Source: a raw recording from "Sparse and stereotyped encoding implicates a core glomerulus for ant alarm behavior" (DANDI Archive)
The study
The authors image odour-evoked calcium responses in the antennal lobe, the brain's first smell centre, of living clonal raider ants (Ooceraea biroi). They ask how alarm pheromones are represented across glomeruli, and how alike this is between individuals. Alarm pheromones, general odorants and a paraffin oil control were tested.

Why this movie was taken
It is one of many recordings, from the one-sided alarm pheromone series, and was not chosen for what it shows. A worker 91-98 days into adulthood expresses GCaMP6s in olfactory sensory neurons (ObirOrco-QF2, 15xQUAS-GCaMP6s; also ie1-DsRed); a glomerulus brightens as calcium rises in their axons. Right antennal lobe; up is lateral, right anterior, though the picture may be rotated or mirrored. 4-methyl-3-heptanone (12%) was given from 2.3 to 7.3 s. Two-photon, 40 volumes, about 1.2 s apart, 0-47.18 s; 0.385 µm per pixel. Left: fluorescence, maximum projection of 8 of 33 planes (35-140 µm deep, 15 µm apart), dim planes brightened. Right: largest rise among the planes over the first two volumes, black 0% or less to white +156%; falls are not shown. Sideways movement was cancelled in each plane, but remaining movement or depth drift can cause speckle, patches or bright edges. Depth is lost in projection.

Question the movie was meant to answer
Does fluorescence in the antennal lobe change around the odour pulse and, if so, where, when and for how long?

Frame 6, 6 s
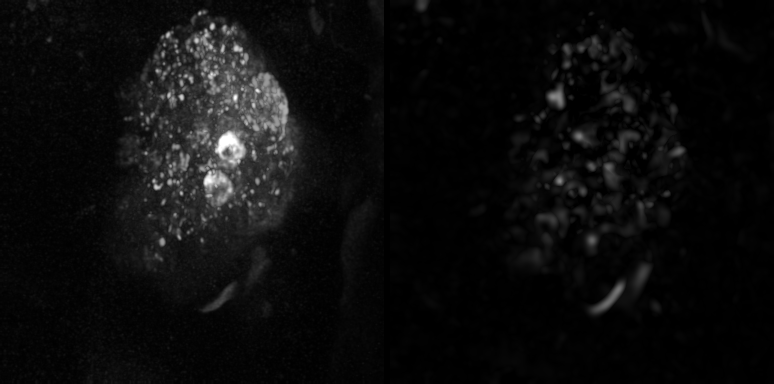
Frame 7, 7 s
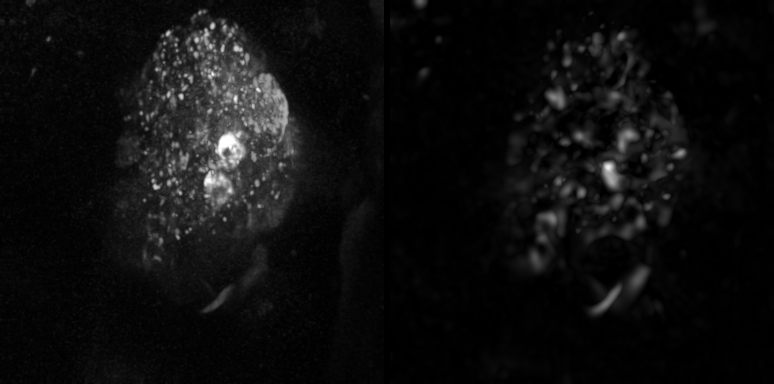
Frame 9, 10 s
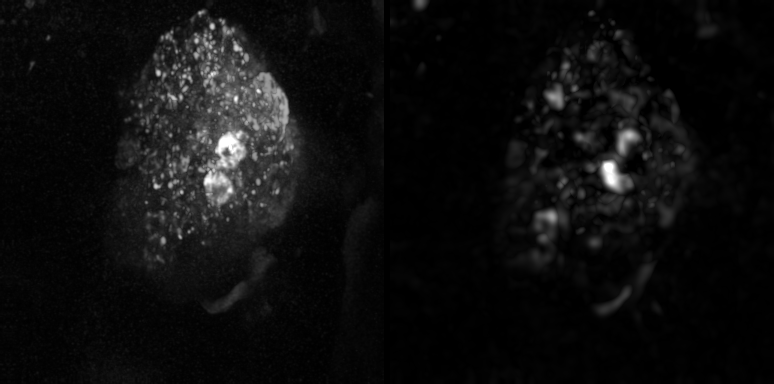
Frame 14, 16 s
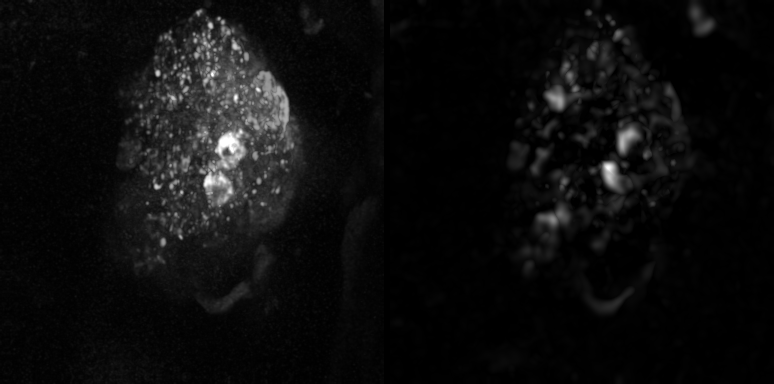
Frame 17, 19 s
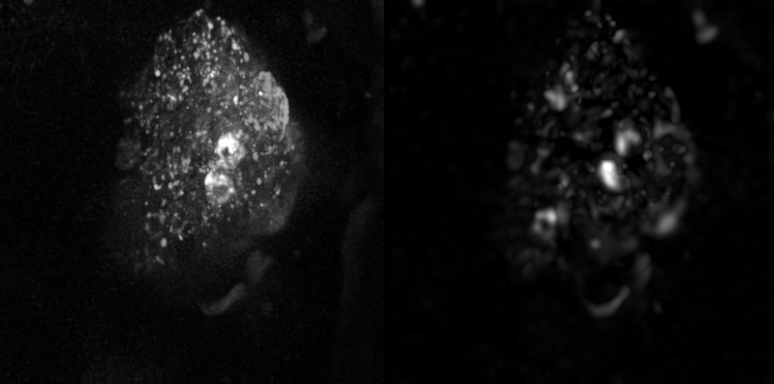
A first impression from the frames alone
One central glomerulus-like body shows a late, very long rise that outlasts the odour pulse. Seen: almost no rise at 4-5 s, a faint one at 6 s, a clear crescent at 7 s (pulse end), near the top of the display by 10-15 s. It is still high, with dips, to about 22 s and clearly lower by 29 s. Nearby arcs and the curved band do not follow this slow envelope, and texture matches at 5, 10, 17 and 29 s go with very different signal levels. Known: GCaMP6s decay alone should not hold a plateau for over 10 s. Inference: sensory terminals of one alarm-responsive glomerulus probably keep firing, or keep calcium high, well after the pulse. This could hold an alarm state longer than the stimulus. Lingering odour or slow depth drift remain possible.

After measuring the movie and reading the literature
Scent response outlasts the pulse, as usual here
A spot in the ant's smell centre brightens near the end of a five-second puff of alarm scent and stays bright for about 20 more seconds, but many other sites in this ant and in three others do much the same, and published methods for this preparation already expect such slow responses.

Three decisive tests are missing: a paraffin oil trial, depth registration with a calcium-independent signal, and an odour measurement at the antenna. The cause of the long tail is therefore untested.

What is seen: beside the lower bright body a compact spot goes from about 25% (frames 4-6) to 109% at 7.3 s and about 150% in frames 9-14, and is below half-peak from 29 s. The left panel brightens too, up to 1.43 times. After removing depth-excursion frames and allowing for texture change and slow drift, a response remains (+87 display points; left panel +0.21, at 97.6% of random patches).

It repeats at the same position in 1 of 1 trials of this ant with the same odour and is absent in 1 of 1 with 6-methyl-5-hepten-2-one. Whole response maps agree between the two same-odour trials (r 0.73) and not with the other ketone (0.15 and 0.06). That favours odour-evoked calcium, about 0.82.

Several measurements go the other way. During a depth excursion at frame 30 the left-panel spot is 1.23 times baseline. The upper body's interior dims while its rim brightens. Texture and drift alone explain 60% of the left-panel trace. The repeat is weaker and usually shorter, 15.7 or 21.8 s to half-peak depending on the patch. Another site rises late with the other ketone.

Could processing have made it? Not wholly, but it shaped it. The two-volume baseline mixes depths and inflates percentages, clipping flattens the top, taking the largest rise among planes favours peaks, and projection hides whether the spot is the lower body or a neighbour.

The first reader's claim that nearby arcs do not follow is wrong: the upper arc correlates 0.97, and 9 of 15 sites chosen by their signal at 4.8-7.3 s outlast the pulse by 9 s or more. So do 15 of 15, 8 of 12 and 14 of 15 sites in three other ants, though 4 of 15 in the repeat. Some are speckle or movement.

Published work makes a late, long response expected: the same group measures the peak over frames 9-14 and area over frames 6-40. A caption says time series of alarm glomeruli, including the 90-day data, are plotted; I could not see it, nor open the source paper. Stimulus-outlasting calcium is also published for fly receptor axons and ant projection neurons. Left as new is only the tail length at one site, which varied between two trials. Continued firing is possible (about 0.35); a lasting alarm state is speculation. A real but ordinary response, scored low.

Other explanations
1. Depth drift or edge change as sole cause. FOR: frame 30, dimming interior of the upper body with bright rim, baseline depth error, 60% of left-panel variance explained by texture and drift. AGAINST: repeat with the same odour and absence with the other, response term after covariates, sideways shift 0.3 px or less. About 0.13; as contributor to size and shape, likely.
2. Lingering odour. FOR: several sites share the envelope; odour at the antenna not measured; adsorption to tubing is known. AGAINST: the review cites 30 ms to 1 s timescales for about 30 odorants in fly set-ups; the companion's flow is 600 mL/min, switched back after 5 s. About 0.3 as main cause of the tail.
3. Slow calcium or indicator clearance. FOR: GCaMP6s is slow (established knowledge). AGAINST: a plateau over 10 s exceeds indicator decay alone; but clipping can flatten a decay into a plateau. About 0.25.
4. A neighbouring glomerulus at another depth, merged by projection. FOR: peak at margin and gap. AGAINST: nothing decisive. About 0.5; changes location only.
5. Spontaneous activity. FOR: late rise elsewhere in the other-ketone movie. AGAINST: same position in both same-odour trials. About 0.05.
Rivals 2 and 3 and persistent firing concern the tail; 1 and 5 concern whether it is a response; 4 is compatible with any.

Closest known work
Nearest: PMC11265976 (opened, partly read). Same species, indicator, odour and laboratory; time series of alarm-responsive glomeruli; PGb responses to 3-hexanone decline more slowly in old ants. Differs: the parts read do not discuss tail length for 4-methyl-3-heptanone. What is left as new: only the tail length at this one site at 12%, which varied between two trials.
PMC5960692 (opened, passages): Drosophila receptor neuron axons with prolonged, stimulus-outlasting calcium, odour pulses checked by photoionisation detector. Other species, odours and indicator.
PMC2841603 (opened, passages): Camponotus projection neurons, slow return over several seconds and some prolonged tonic components after 1 s odours. Other cell type.
PMC6890726 (opened, passages): odour decay at the antenna must be measured.
PMC3499765 (opened, passages): fly receptor-dependent response dynamics.
PMC9941220 (opened, passages): 4-methyl-3-heptanone as raider ant alarm pheromone; no imaging in the passages read.

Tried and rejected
Sideways shift as cause: rejected. Uniqueness of the crescent: rejected. My earlier statement that depth excursions do not brighten the crescent: withdrawn for the left panel (1.23x at frame 30); it holds only for the display signal. My earlier comparison of other ants used sites chosen on frames 9-16, which favours long responses; replaced by sites chosen at 4.8-7.3 s, same conclusion. In the repeat movie only 4 of 15 sites so chosen outlast the pulse by 9 s, and in the other-ketone movie no site passed the 25% threshold. Ant rec_15991935: 4 of its 12 sites never fall below half, which may be drift; rec_15996027 re-rises to over 100% near 40 s, probably movement. Exact durations: not trusted. One script failed and was rerun. Registration of the same-ant movies rests on the two bodies (match 0.89, 0.83): position only, not depth.

